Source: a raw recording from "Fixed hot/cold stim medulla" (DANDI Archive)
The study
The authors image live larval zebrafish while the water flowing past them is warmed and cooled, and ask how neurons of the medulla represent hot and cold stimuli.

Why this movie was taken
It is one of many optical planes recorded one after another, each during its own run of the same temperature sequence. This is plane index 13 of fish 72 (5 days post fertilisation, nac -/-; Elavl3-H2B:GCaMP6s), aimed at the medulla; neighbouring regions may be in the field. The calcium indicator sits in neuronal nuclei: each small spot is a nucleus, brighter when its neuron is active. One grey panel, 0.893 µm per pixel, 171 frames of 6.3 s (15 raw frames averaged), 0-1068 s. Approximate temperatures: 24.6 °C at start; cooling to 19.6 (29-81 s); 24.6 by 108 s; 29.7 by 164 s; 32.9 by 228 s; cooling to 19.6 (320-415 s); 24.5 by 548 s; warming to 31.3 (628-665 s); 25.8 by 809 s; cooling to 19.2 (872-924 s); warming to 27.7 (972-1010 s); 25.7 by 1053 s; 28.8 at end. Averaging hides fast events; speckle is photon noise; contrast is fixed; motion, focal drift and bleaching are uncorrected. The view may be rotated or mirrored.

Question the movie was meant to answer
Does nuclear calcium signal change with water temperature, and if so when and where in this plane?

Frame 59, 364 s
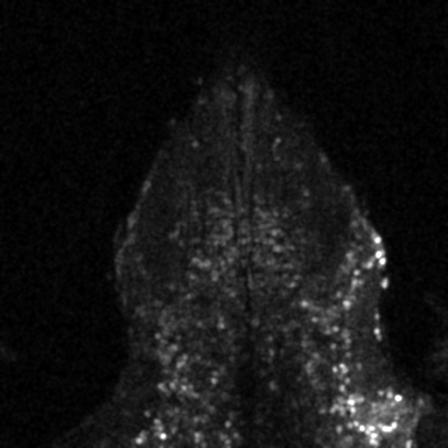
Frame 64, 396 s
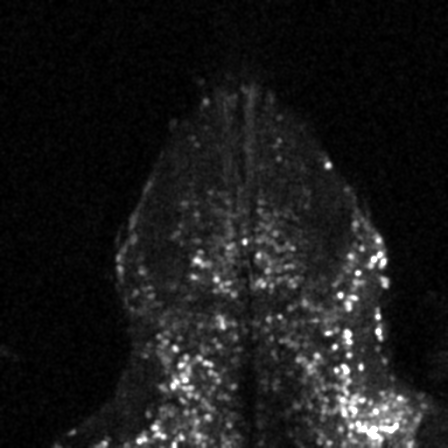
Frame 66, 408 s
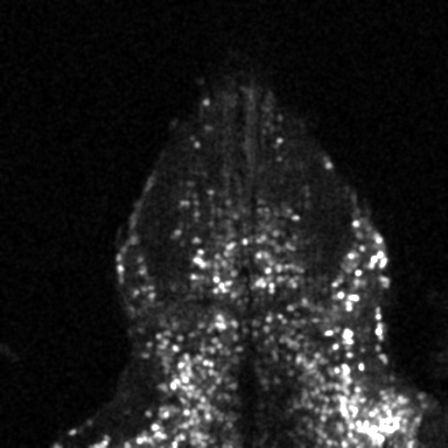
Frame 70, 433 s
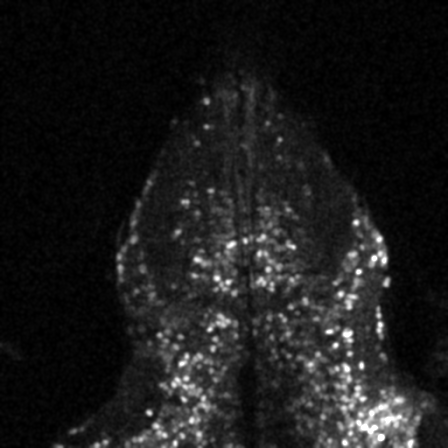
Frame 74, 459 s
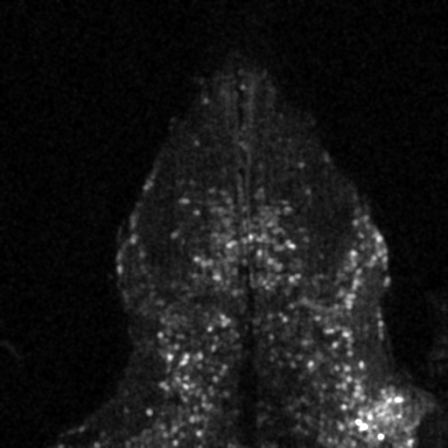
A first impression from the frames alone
Recruitment runs from lateral and broad-end groups to paramedian groups, and the late group holds on longer in the cold. In the second cooling the chain, column and broad ends lead at 364 s, while paramedian clusters strengthen only from about 383 s and then lose less during 433-459 s. The last fast cooling repeats the order (broad ends and chain by 880-886 s, paramedian by 905 s). The weaker third cooling stops before clear paramedian recruitment. Inference: early cells may carry cooling rate, and paramedian cells an integrated, cold-level or motor-related signal, so position in the plane may reflect a processing sequence.

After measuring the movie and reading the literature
Midline hindbrain cells join cold responses later
In one zebrafish larva, 43 of 51 cold-responding nuclei in a cluster beside the hindbrain midline brightened later than the typical nucleus at the side or broad end of the plane during the largest cooling, a loose order that a neighbouring plane repeated but a second fish did not clearly show, and that did not prove to be a split between cells coding cooling rate and cells coding cold.

The first reader's explanation did not survive testing. If early cells carried cooling rate and late cells cold level, the two groups should differ cell by cell. Fitted on the second cooling and asked to predict the others, a cold-level model beat a cold-gated rate model in 39 of 49 paramedian and 74 of 108 lateral ROIs (p=0.18), and in 60 of 79 and 95 of 130 in plane 11 (p=0.74). Both models predicted poorly. A motor origin could not be tested without tail data.

What is seen is a loose order. When the water cools, nuclei in the chain, column and broad ends brighten first: in the second cooling they stood at 0.34 of peak at 377 s, the paramedian cluster at 0.07. Of the paramedian ROIs, 43 of 51 reached half-rise later than the lateral median; in the first and last coolings 29 of 39 and 29 of 41 did, and 17 of 31 were late in all three, against 10 of 66 lateral ROIs. The median lags were 15.3 s [8.7, 22.4], 7.4 s [2.8, 10.2] and 5.2 s [-0.6, 11.4]. The cooling to 25.8 °C recruited fewer paramedian ROIs (13/45 against 65/105), though not significantly so at a stricter cut. A colder recruitment point would fit, but it rests on group medians and approximate bath temperatures.

The later hold needs correcting. Both groups fell together until about 452 s and separated only from 465 s; 36 of 51 paramedian ROIs then held more than the lateral median. With late-peaking ROIs excluded the difference vanished in the second cooling.

Measurements against a spatial sequence: no clean gradient with distance from the midline (partial about -0.06), stronger effects of amplitude and the long axis, and no lag after amplitude matching in the generic split.

Could the recording have made it? Averaging to 6.3 s blurs but should not order regions. The temperature-driven focus overshoot at 390-415 s coincides with paramedian brightening, and uneven brain cooling or tilt could also give an order. Tile means keep the sign but shrink the lag to about 5 s. The late hold falls in stable focus.

Of four usable other movies, plane 11 repeats it, plane 7 partly; plane 6 and the second fish do not resolve it. This is one animal.

Nearest opened paper: PMC9946826, early-transient and late-sustained cool neurons in mouse cortex. Left as new is only the zebrafish medulla placement. The source paper was not found. Raw 2.4 Hz data with focus and tail tracking, and ramps from different starting temperatures, would decide it.

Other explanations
1. Temperature-driven focus change (about 20% as main cause; contributes). For: passive-structure correlation to both references is lowest at 390-415 s, as paramedian cells brighten. Against: the structure matches the cold reference at 0.95-0.99 from 465 to 503 s, when the hold difference appears; inactive ROIs differ by a median of 0.8-3.9 units between warm and 24 °C (95th percentile up to 32 in the right broad end) against cold responses of about 30-67; bright-pixel levels rise and fall alike in planes 7, 11, 13. A tilted fish, regions coming into focus at different times, is not excluded. Matching planes to measure depth failed.

2. Amplitude or saturation (about 15%). For: larger responses rise earlier (partial -0.28) and amplitude matching removes the generic medial-lateral lag. Against: the defined paramedian lag survives without near-saturated ROIs in the 2nd cooling (+9.6 s; plane 11 +12.1 s [1.9, 22.3]).

3. Uneven cooling of the brain, sides or broad end first (about 10%). Gives the same order, including the long-axis trend. Not testable here; does not by itself give the hold difference.

4. Swim-related recruitment (about 5%). Needs tail data, not available. For: 24/89 paramedian ROIs fire in the warm-water burst at 214 s. Against: among the 53 cold-responding ones (18 burst), burst size does not predict hold (rho -0.02) or half-rise (rho 0.16, p=0.24).

5. Non-sensory calcium rise in cold. For: hindbrain calcium surge in gradual cooling to 11 °C (PMC8996001). Against: milder cold here, signal falls while cold persists, repeats three times.

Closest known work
Nearest: PMC9946826 (opened, passages), mouse insular cortex. Cool-responsive neurons form short-latency transient and delayed sustained types; thermal cells are arranged salt-and-pepper. Same: late goes with sustained (here rho 0.19 in the 2nd and 0.44 in the last cooling). Differs: mouse, subsecond latencies, no spatial order. What is left as new: a loose positional order in the medulla of one zebrafish larva.
PMC8374708 (opened, passages): mouse lamina I projection neurons; cooling responses decline at stable cold and follow the end temperature. Same: adapting, level-dependent cold responses. Differs: spinal cord, no early/late map.
PMC8996001 (opened, passages): zebrafish larvae, nuclear GCaMP6s, gradual cooling to 11 °C gives a pretectal and hindbrain calcium surge with onset maps. Differs: anaesthetic-depth cooling, read as a metabolic wave; no paramedian/lateral order in the passages read.
PMC9831669, PMC13541626 (opened, passages): do not report this in the passages read.
From memory only: zebrafish heat-circuit work with fast and slow hindbrain ON/OFF temperature cells.

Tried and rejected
Rate code in early cells vs level code in late cells: no group difference in held-out cell fits. Ungated rate: poor fit. Clean lateral-to-medial gradient: partial about -0.06. Slower paramedian decay at 433-459 s: not seen. Under the stricter early-peak rule the 2nd-cooling hold difference disappears (0.35 vs 0.30, p=0.3), so part of it comes from ROIs that peak late. Burst membership as cause of holding: no correlation. Depth from matching plane 13 to 11: correlations too low. First-cooling hold: cold too brief, only re-measures lateness (values are lower in paramedian). Fish 92 registration failed. One script crashed and was rerun.

